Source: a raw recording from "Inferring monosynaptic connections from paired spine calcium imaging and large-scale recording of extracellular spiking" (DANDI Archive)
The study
The authors grow embryonic rat cortical neurons on high-density microelectrode arrays of 26,400 electrodes, image calcium in dendrites and spines while about 1,000 electrodes record spiking across the network, and ask whether the neuron driving a given spine can be identified by matching its calcium signal to the spike trains.

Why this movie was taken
It is one of many paired recordings, not chosen for what it shows. Spontaneous activity in Wistar rat culture 2282; no stimulus or drug is recorded. Spinning-disk confocal imaging of one plane; the calcium indicator is not named and brightens when calcium rises. Left: fluorescence (fixed contrast, gamma 0.6). Right: dF/F of the same field against each pixel's 25th percentile in this clip, black -1.7% to white +87.5%, with dim pixels damped; camera offset is not removed, so true changes are understated. A faint regular grid, if seen, is the chip's electrodes. Acquired at 7.3 frames/s, two raw frames averaged per movie frame (about 0.27 s), so faster changes are blurred; 160 frames, 0 to 43.35 s, an excerpt of a longer recording. Pixels binned 2x2 and resized; no motion or bleaching correction; scale not recorded. Spikes of 78 units were recorded simultaneously, not necessarily from the cells in view.

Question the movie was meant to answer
Which cell bodies, dendrites or spines change in calcium during spontaneous activity, when and where, and how does this relate to the recorded spiking?

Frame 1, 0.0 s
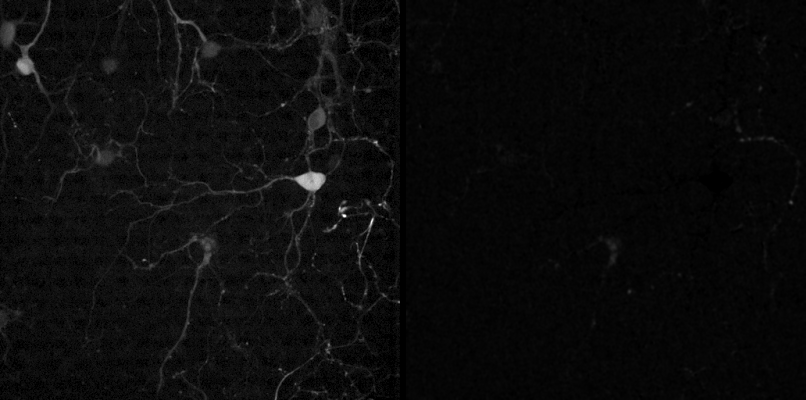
This is a sparsely labelled network of rat cortical neurons, with cell bodies, branching dendrites and thin beaded processes lying on an electrode array. When a neuron fires, voltage-gated calcium channels let calcium into its soma, dendrites and axonal boutons. At an excitatory synapse, glutamate can instead raise calcium mainly in one spine, through NMDA receptors. The indicator reports both, so the spatial extent of a rise helps separate a cell's own firing from a local input, and the array supplies candidate presynaptic spike trains. Indicators usually decay over hundreds of milliseconds or longer, so each signal outlasts its spikes.

The network is mostly quiet as the clip opens. The brightest neuron sits at or below its own baseline in dF/F, so its brightness probably reflects high indicator content or resting calcium rather than present firing. A thin, beaded process curving past it is modestly raised along much of its length, most strongly at a few swellings. That continuity suggests an action potential in an axon, or possibly a thin dendrite, rather than one synaptic input. The neuron below and to its left is also faintly raised at its soma and proximal process. Both signals may be decaying from activity before the clip; the listed peaks of array firing start only at 0.2 s, so they cannot test this.

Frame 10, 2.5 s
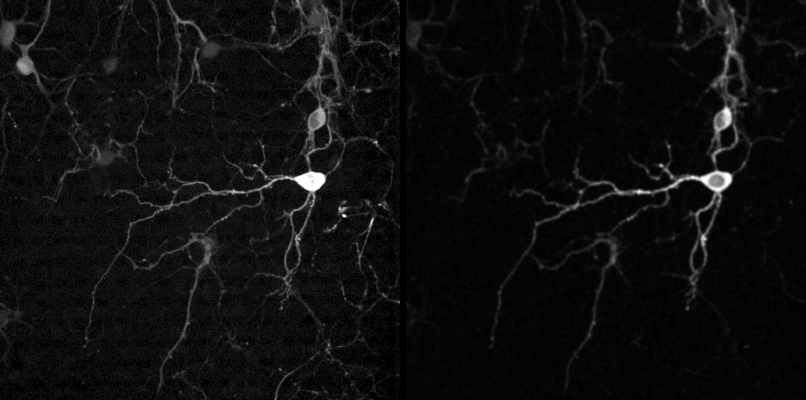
The network has moved from one modest volley, through near silence, to a burst shared by several neurons. At about 0.3 s, with a peak of array firing at 0.2 s, the brightest neuron's soma and dendrites rise together to their fine branches, joined by the mid-left processes and branches above the upper neuron, whose own soma stays silent; the signal is largely gone by 0.8 s. That whole-cell pattern probably reflects a few of the brightest neuron's own spikes, carried into the dendrites by back-propagation. At 1.4 s the mid-left processes rise faintly, with a trace in the brightest neuron's dendrites.

By 2.5 s, within one frame of quiet, the brightest neuron rises far more, out to its thin distal branches, joined by the neuron just above it and, more weakly, the one below and to its left. Others toward the upper left respond only faintly. The array's firing peaks at 2.3 s, so this is a network burst, probably synchronised by recurrent excitation. In both strongly active somata the centre lags the rim, probably because calcium enters at the membrane and reaches the nucleus later.

The beaded process was faintly raised again at 2.2 s while the brightest neuron was silent, so it probably belongs to another cell.

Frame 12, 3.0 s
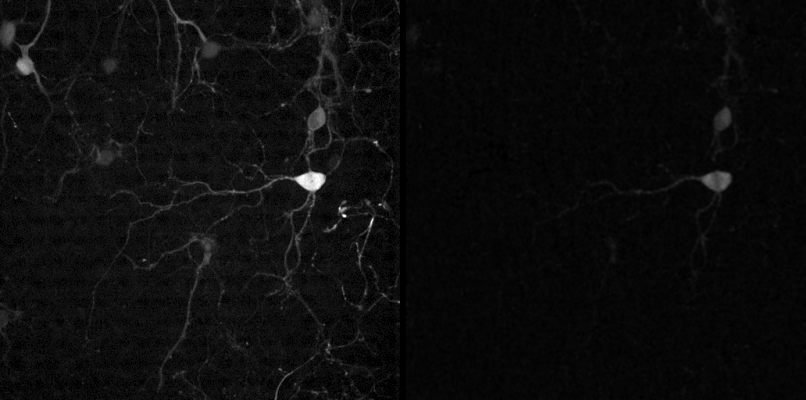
The burst has ended and the neurons are clearing calcium, with no second rise to suggest further strong firing. The brightest neuron and the one above it dim together through 2.7 and 3.0 s, while the weaker responders, including the cell below and to the left, are almost back to baseline. A brief shared volley fits this better than sustained firing, though single spikes could be hidden in the decay.

Within each active neuron, the dendrites recover before the soma. Fine distal branches have nearly vanished by 3.0 s, while the somata and the thicker proximal dendrite still hold a signal. Thin processes have more membrane per unit volume, so pumps and exchangers probably empty them faster.

In the brightest soma the rim falls steeply while the centre changes much less, and the two are nearly equal by 3.0 s. This supports delayed calcium entry into the nucleus, with slower clearance there, although dye-bound calcium could also equilibrate this way.

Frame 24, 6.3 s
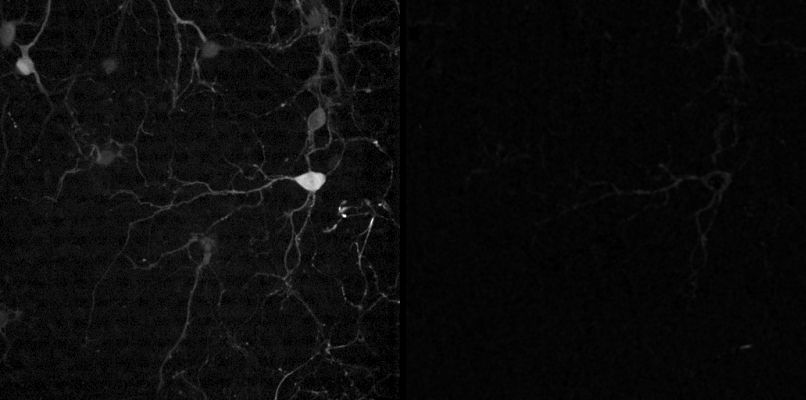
The network fires a second shared burst, recovers, then begins a much weaker event. The brightest neuron and the one above it are nearly at baseline by 3.5 s. By 4.1 s both are strongly raised through somata and dendrites, while the lower-left neuron and several processes toward the upper left respond weakly. Recurrent excitation probably recruited them together; the beaded process past the brightest soma also rises, so its parent cell may have joined.

At 4.1 s both somata have bright rims and darker centres; by 4.6 s the centres have filled while the dendrites fade. This repeats the earlier nuclear lag and faster dendritic clearance.

At 6.3 s the brightest neuron's rim and dendrites are faintly raised around a dark centre, with weaker traces in the neuron above. This suggests fresh entry, probably from few spikes, caught before calcium reached the nucleus.

A short segment near the lower right stays raised from 4.6 to 6.3 s, outlasting the dendritic transients; local calcium or a moving organelle could explain it.

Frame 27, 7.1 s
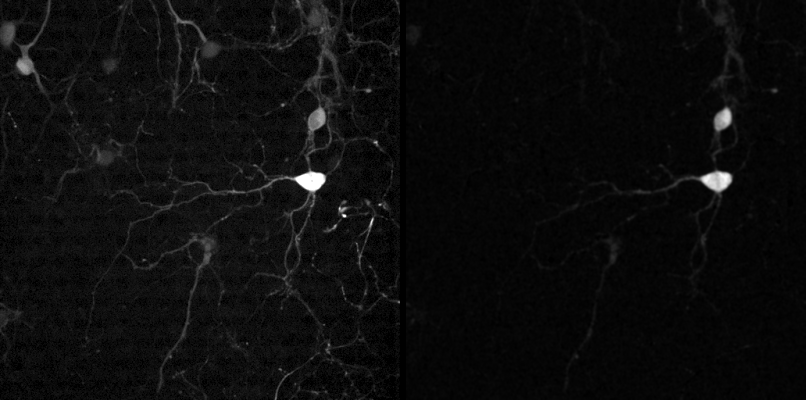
The network fires a third shared burst, so the faint rise at 6.3 s now looks like its leading edge, probably the first spikes, rather than a separate weak event. By 6.5 s calcium has risen through the brightest neuron to its distal dendrites and through the neuron above. The lower-left neuron responds clearly along its long process but less at its soma, while the upper-left cells remain weak. Near-simultaneous recruitment again favours recurrent excitation, probably after synapses recovered from the previous burst.

Back-propagating spikes probably supply much of the dendritic calcium. Small bright spots on the branches could include synaptic calcium, but the widespread rise hides any single-spine input.

From 6.8 to 7.1 s dendrites fade sharply while both upper somata stay raised and their centres catch up with their rims, repeating the earlier clearance and nuclear lag. No renewed dendritic rise suggests further strong firing. The short lower-right segment is no longer evident.

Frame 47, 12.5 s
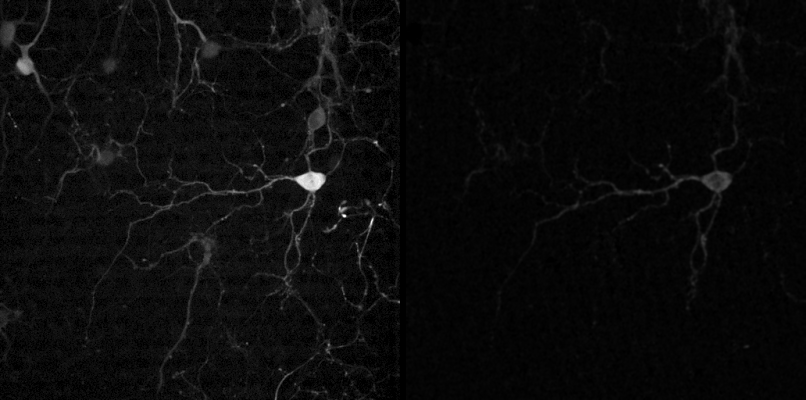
The network keeps firing in repeated volleys, but recruitment now differs between cells. After near-complete recovery by 8.5 s, both upper neurons rise together at 9.0 s, dendrites first with dark somatic centres, while the lower-left neuron and the one at mid-left respond weakly. By 9.8 s dendrites have faded and the centres have filled, as before.

At 10.6 and 11.7 s the brightest neuron has fresh dendritic calcium, but the neuron above is only faintly raised. At 12.5 s the brightest cell shows a weak rise with a darker centre, while its neighbour's soma is at baseline. The two therefore do not always fire together; probably weaker network drive, or incomplete synaptic recovery, leaves the neighbour below threshold. This could also be the leading edge of a larger burst, as at 6.3 s.

With the neighbour silent, the brightest neuron's ascending dendrite can be followed past it into the branches above, so some of that arbor probably belongs to the brightest cell.

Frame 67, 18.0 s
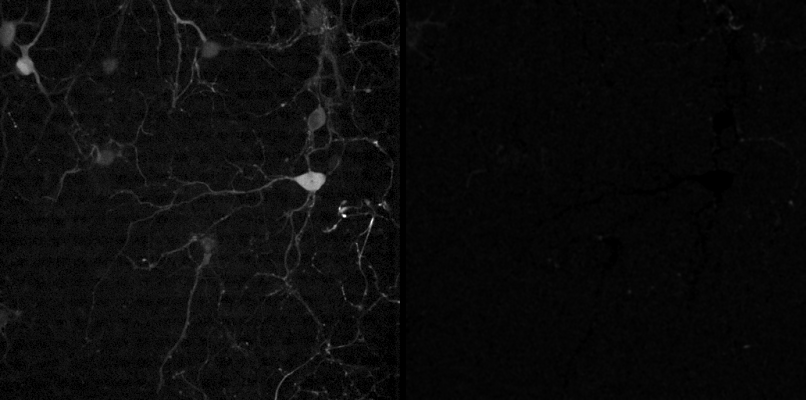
The network now fires volleys about a second apart, and the two upper neurons join them unequally. The brightest neuron's rise at 12.5 s was a leading edge: at 12.8 s its soma and dendrites rise strongly and the lower-left, mid-left and upper-left cells join, but the neighbour stays at baseline. At 13.6 s the brightest neuron and the mid-left processes rise, and at 13.9 s the neighbour joins strongly, a frame late. At 14.4 s both upper cells are only decaying from that shared volley. At 14.7 and 16.1 s the brightest fires strongly again, with the neighbour barely responding and then silent. Array firing peaks near each of these times, so these are network volleys that often fail to bring the neighbour to threshold; probably each cell integrates partly different inputs, or has its own spike threshold.

At 16.9 s the mid-left processes and branches above and below the neighbour are raised while both upper somata are dark, fading by 17.2 s. This is a volley that recruits neither; another cell's neurites probably run through that arbor, though subthreshold input is possible.

By 18.0 s both somata are below baseline, probably nearer true rest after a pause, since frequent firing lifts the reference. The beaded process is again faintly raised while both are silent, supporting another parent cell.

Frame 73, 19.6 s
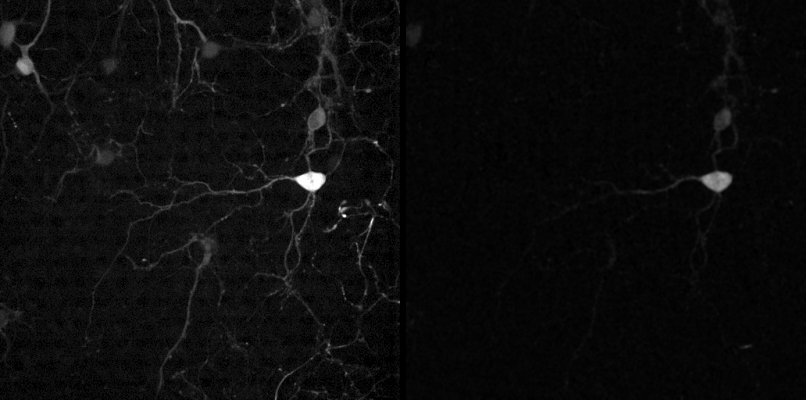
The network ends its pause with a shared burst that recruits cells in steps. At 18.5 s the mid-left neuron is already faintly raised at its soma and a process, and a thin process at the lower right edge is clearly raised, while both upper somata remain below baseline. By 18.8 s the brightest neuron has calcium throughout its dendrites and somatic rim, but its neighbour's soma is still dark. By 19.1 s the neighbour and lower-left neuron have joined, with weaker rises in processes toward the upper left.

These lags span roughly one frame each, far longer than a single synaptic delay. Excitation probably built up through several synaptic steps until less excitable cells reached threshold; the order alone does not show who drives whom. The pause may have let synapses recover, helping the activity spread.

The brightest neuron's ascending dendrite again stands out past its silent neighbour at 18.8 s, strengthening that assignment. By 19.6 s dendrites have largely cleared and the brightest soma is nearly uniform, with no sign of renewed strong firing.

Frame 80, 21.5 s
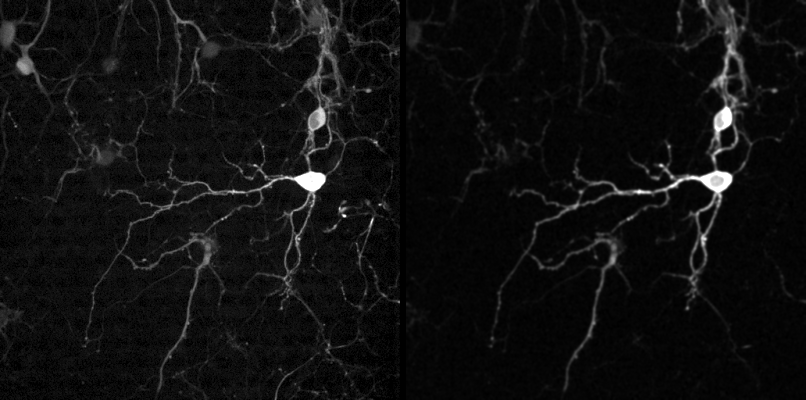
The network falls mostly silent, then fires a strong shared burst. At 20.2 s the brightest neuron has fresh calcium throughout its dendrites, including the ascending one, while the neighbour's soma keeps fading. This is probably one or a few spikes in the brightest cell alone. By 20.7 s only a trace remains at its soma, and at 21.0 s it is below baseline. Meanwhile the soma at the far upper left rises by itself, as much at 21.0 s as in the shared bursts, close to a small peak of array firing, so the pause contains activity in other cells.

At 21.3 s the mid-left neuron's processes and some branches around the neighbour are faintly raised while the brightest soma is still dark. One frame later both upper neurons are strongly raised to their fine branches, the lower-left neuron has joined, and upper-left processes respond weakly. Mid-left activity was also early at 18.5 s, so that cell may join early in the build-up, though two cases cannot show that it leads. Both upper somata again have rims ahead of their centres, as expected for new calcium entry.

The short lower-right segment had reappeared and stayed raised through the silence, so its signal probably does not follow these neurons' spiking.

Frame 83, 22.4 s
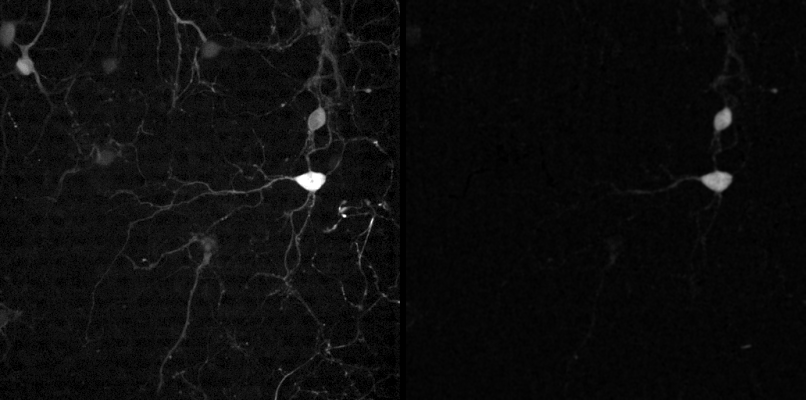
The burst ends within about a frame of its peak, and the neurons spend the rest of the interval clearing calcium. By 21.8 s dendrites are already fading in both upper neurons and the lower-left cell, while the centre of the brightest soma is still rising to meet its rim (display saturation hides any remaining difference). By 22.4 s both upper somata are nearly uniform and only the thicker proximal dendrite keeps a clear trace. Even after this strong burst, recovery follows the earlier order, so it probably reflects cell geometry and nuclear equilibration more than burst size.

The thin process at the lower right edge runs against this trend: already raised at 21.5 s, it brightens further at 21.8 s, then fades. It may be an axon or dendrite of an unseen cell that kept firing slightly longer.

A small swelling beside the upper neuron's branches stays raised as neighbouring processes clear, suggesting slower local extrusion or separate calcium entry. The short lower-right segment also persists.

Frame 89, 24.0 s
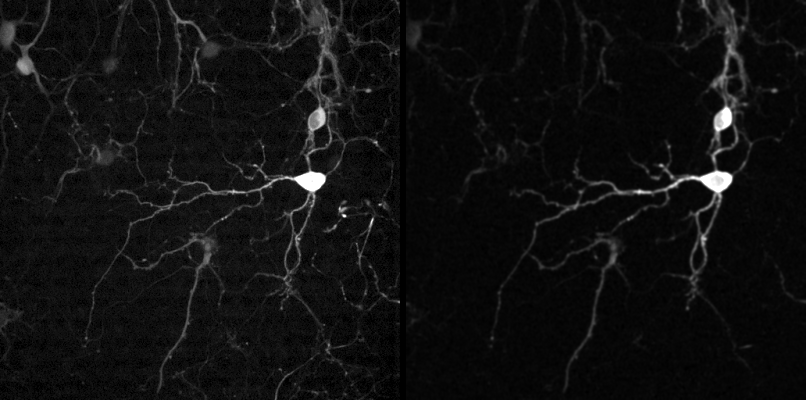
The network empties its calcium, then ignites another shared burst, with the neighbour again recruited late. Dendrites clear first and the somata follow over about a second; by 23.4 s the brightest soma is at baseline while its neighbour keeps a faint residue. Nothing clearly builds at 23.4 s; any mid-left rise is within its usual fluctuation. By 23.7 s the mid-left processes are raised and the brightest neuron has calcium in its somatic rim and out to its distal dendrites, while the neighbour's soma is only weakly raised and the lower-left cell nearly silent. By 24.0 s both have joined strongly, with weaker rises in the upper-left processes.

As at 13.9 and 19.1 s, the neighbour follows the brightest cell by about a frame, so this order may reflect stable differences in excitability or connectivity; a mid-left lead is not clear this time. About 2.5 s separates this burst from the last, similar to several earlier intervals, but the volleys around 13 s were only about a second apart, so synaptic recovery need not fix the pace.

The thin process at the lower right edge also rises by 23.7 s, with the first cells.

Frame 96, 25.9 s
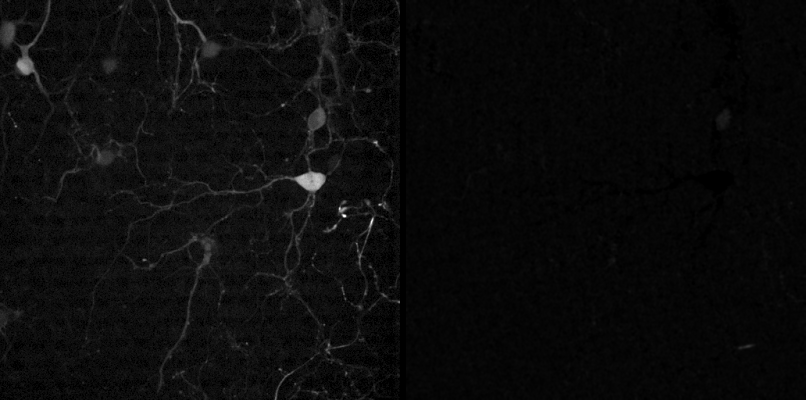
The network falls silent after the burst, and its neurons clear calcium with no visible renewed rise through 25.9 s. Thin branches and the lower-left cell fade first, most steeply by 24.3 s. Both upper somata are nearly uniform by 24.5 s, so cytoplasm and nucleus have probably come close to equilibrium.

The two upper neurons then appear to part ways. The brightest drops to about its reference by 25.4 s and below it, along its leftward dendrite too, by 25.9 s, while the neighbour's soma still holds a weak signal. This is not slower clearance in the neighbour: its fluorescence falls by about 28% per frame, slightly faster than the brightest cell's 25%. The brightest cell fires more often, which lifts its 25th percentile, so it reaches "baseline" while still holding calcium. Its undershoot fits a return toward true rest, as at 18.0 s.

The short lower-right segment remains raised throughout this silence, further separating it from the bursts.

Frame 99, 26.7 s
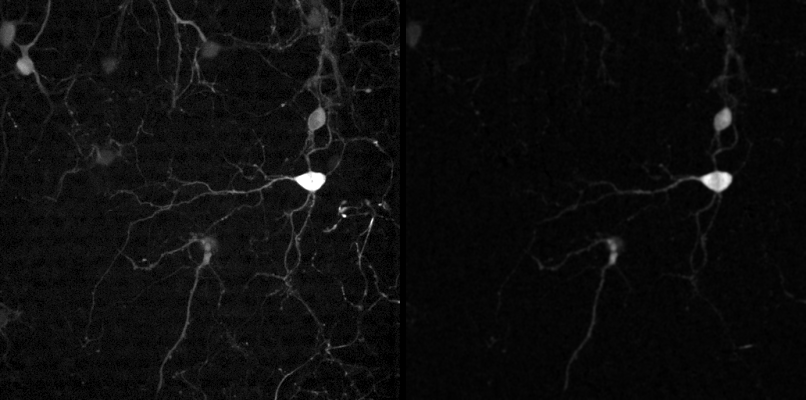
The network breaks its silence with a strong shared burst, this time without a visible staged build-up. At 25.9 s nothing foreshadows it; by 26.2 s both upper neurons, the lower-left cell and the mid-left processes are all raised, with weaker responses toward the upper left. Recruitment probably fitted within one averaged frame, so the earlier order of joining can be neither confirmed nor excluded. The shared bursts since about 18.8 s fall roughly 2.5 s apart. A recovery process, such as synaptic replenishment or decay of afterhyperpolarisation, may contribute; in disinhibited cortical cultures, burst intervals were best explained by both short-term depression and slower adaptation (PMC3795681). Volleys only about a second apart around 13 s show that no fixed recovery time is required.

Calcium again appears first in dendrites and somatic rims. The brightest soma's centre largely fills by 26.4 s, and by 26.7 s the dendrites have faded sharply while both somata remain raised. The neighbour's slower-filling zone lies to one side, probably an eccentric nucleus.

The mid-left processes are already fading at 26.4 s, when the lower-right edge process is strengthening, so activity or clearance differs between cells even within this burst.

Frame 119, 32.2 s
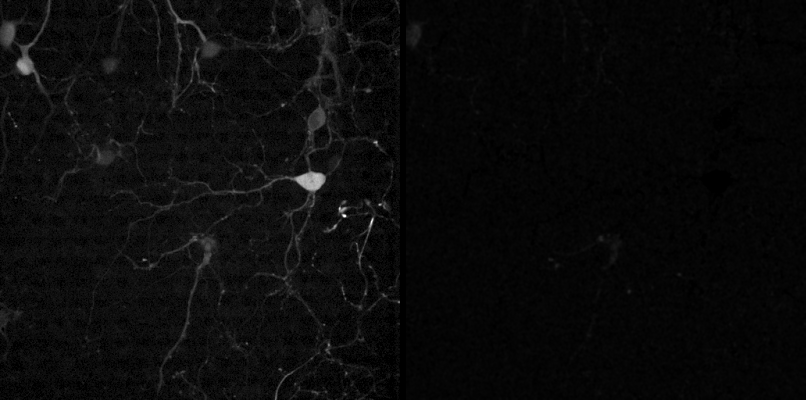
The network fires another strong shared burst about 2.3 s after the last, then only smaller volleys with other mixes of cells. At 28.4 s the cells begin to rise together, and at 28.6 s both upper neurons are raised to their fine branches, joined by the lower-left cell and, weakly, the mid-left and upper-left processes. At 29.7 s the brightest neuron fires again with the upper-left cell and mid-left processes, while the neighbour's soma only fades. At 30.8 s the lower-left cell alone rises faintly; a string of small spots beside it keeps brightening to 31.4 s as its soma fades. These are probably boutons or slowly clearing swellings, though scattered synaptic inputs are possible.

At 31.6 s a weak but widespread volley follows: the brightest neuron's dendrites and somatic rim rise faintly around a dark centre, with the mid-left and upper-left cells and branches around a silent neighbour, and the lower-left cell strengthens to 31.9 s. Array firing then is as high as in the 28.4 s burst, so the wider network fires while these two upper neurons give few spikes or none. The faint lower-left soma at 32.2 s is the tail of this volley.

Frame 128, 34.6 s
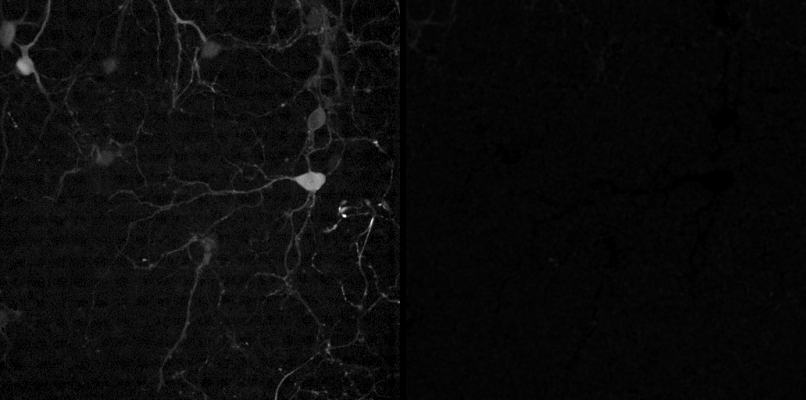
The network rests, about three seconds after the weak volley at 31.6 s and six after the last strong shared burst, with both upper neurons silent. The lower-left cell finishes clearing that volley by 32.7 s.

At 33.0 s the mid-left neuron's processes rise weakly and together, then fade by 33.3 s, probably after one or a few of its own spikes. No burst follows, as after its small rise at 1.4 s, so this cell's activity is not sufficient to ignite one; other cells probably have to join. At 34.6 s, faint traces appear in the farthest upper-left processes.

The brightest neuron is now below reference along its leftward and descending dendrites as well as its soma, at its lowest fluorescence of the clip so far. Dendrites lose most of each transient within a second, so this may reveal a slow tail of residual calcium that frequent bursts normally prevent from clearing. A bright cell that barely joins the bursts has lost only a percent or two, so bleaching is unlikely to be the main cause.

A small spot at the end of the lower-left cell's side process stays raised until about 34.4 s, suggesting local calcium or a moving organelle rather than spiking.

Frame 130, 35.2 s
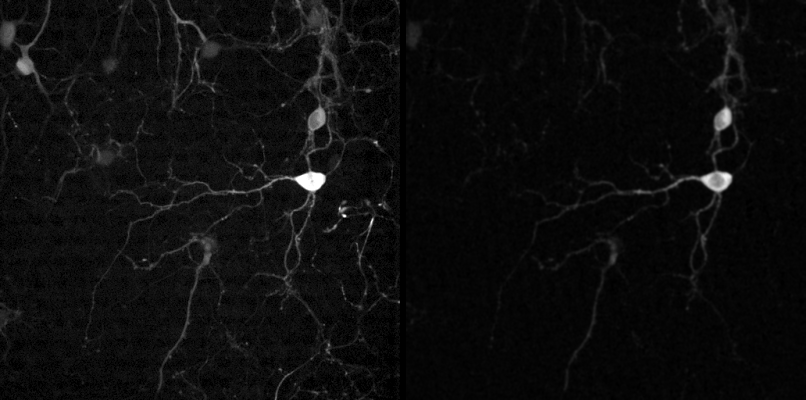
The network ends a rest of about three seconds, six since its last strong shared burst, with another strong shared burst, already fading by 35.2 s. At 34.9 s both upper neurons have calcium out to fine branches, the lower-left cell responds more clearly along its processes than at its soma, and the mid-left and upper-left processes rise weakly. The rest may have left synapses well replenished, so once enough cells fired, excitation spread within one averaged frame.

The mid-left neuron shows no lead this time. The faint upper-left traces at 34.6 s came just before the burst, so they may have been part of its build-up, though they do not show where it began.

By 35.2 s dendrites have dimmed sharply while both somata stay raised, the brightest with its centre still behind its rim, as expected for delayed nuclear filling. One stretch of its leftward dendrite was brighter than its surroundings at the peak; local calcium entry is possible, but better focus there could also explain it.

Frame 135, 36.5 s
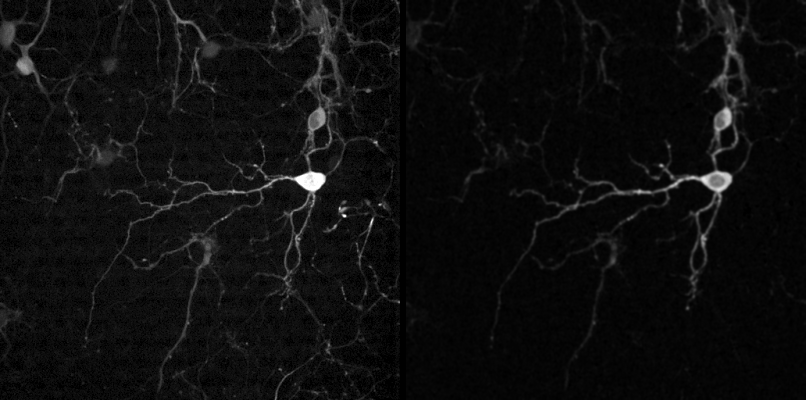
The network fires again about 1.6 s after the last burst, so even two strong shared bursts need not be 2.5 s apart. The 2.5 and 4.1 s bursts were similarly close, and ongoing background input probably helps set each start.

Clearance first follows the usual order: dendrites are faint by 35.4 s, and the brightest soma is almost at reference by 36.3 s while its neighbour keeps a trace. The mid-left processes may flicker at 36.0 s, but nothing clearly builds at 36.3 s. By 36.5 s both upper neurons have calcium to their fine branches, with somatic rims ahead of centres. The mid-left and upper-left processes join weakly, as does the lower-left cell.

The same stretch of the brightest neuron's leftward dendrite again stands out, so a fixed local property is likely: denser calcium channels, or simply better focus. The spot on the lower-left cell's side process lingers between bursts, consistent with slow local clearance.

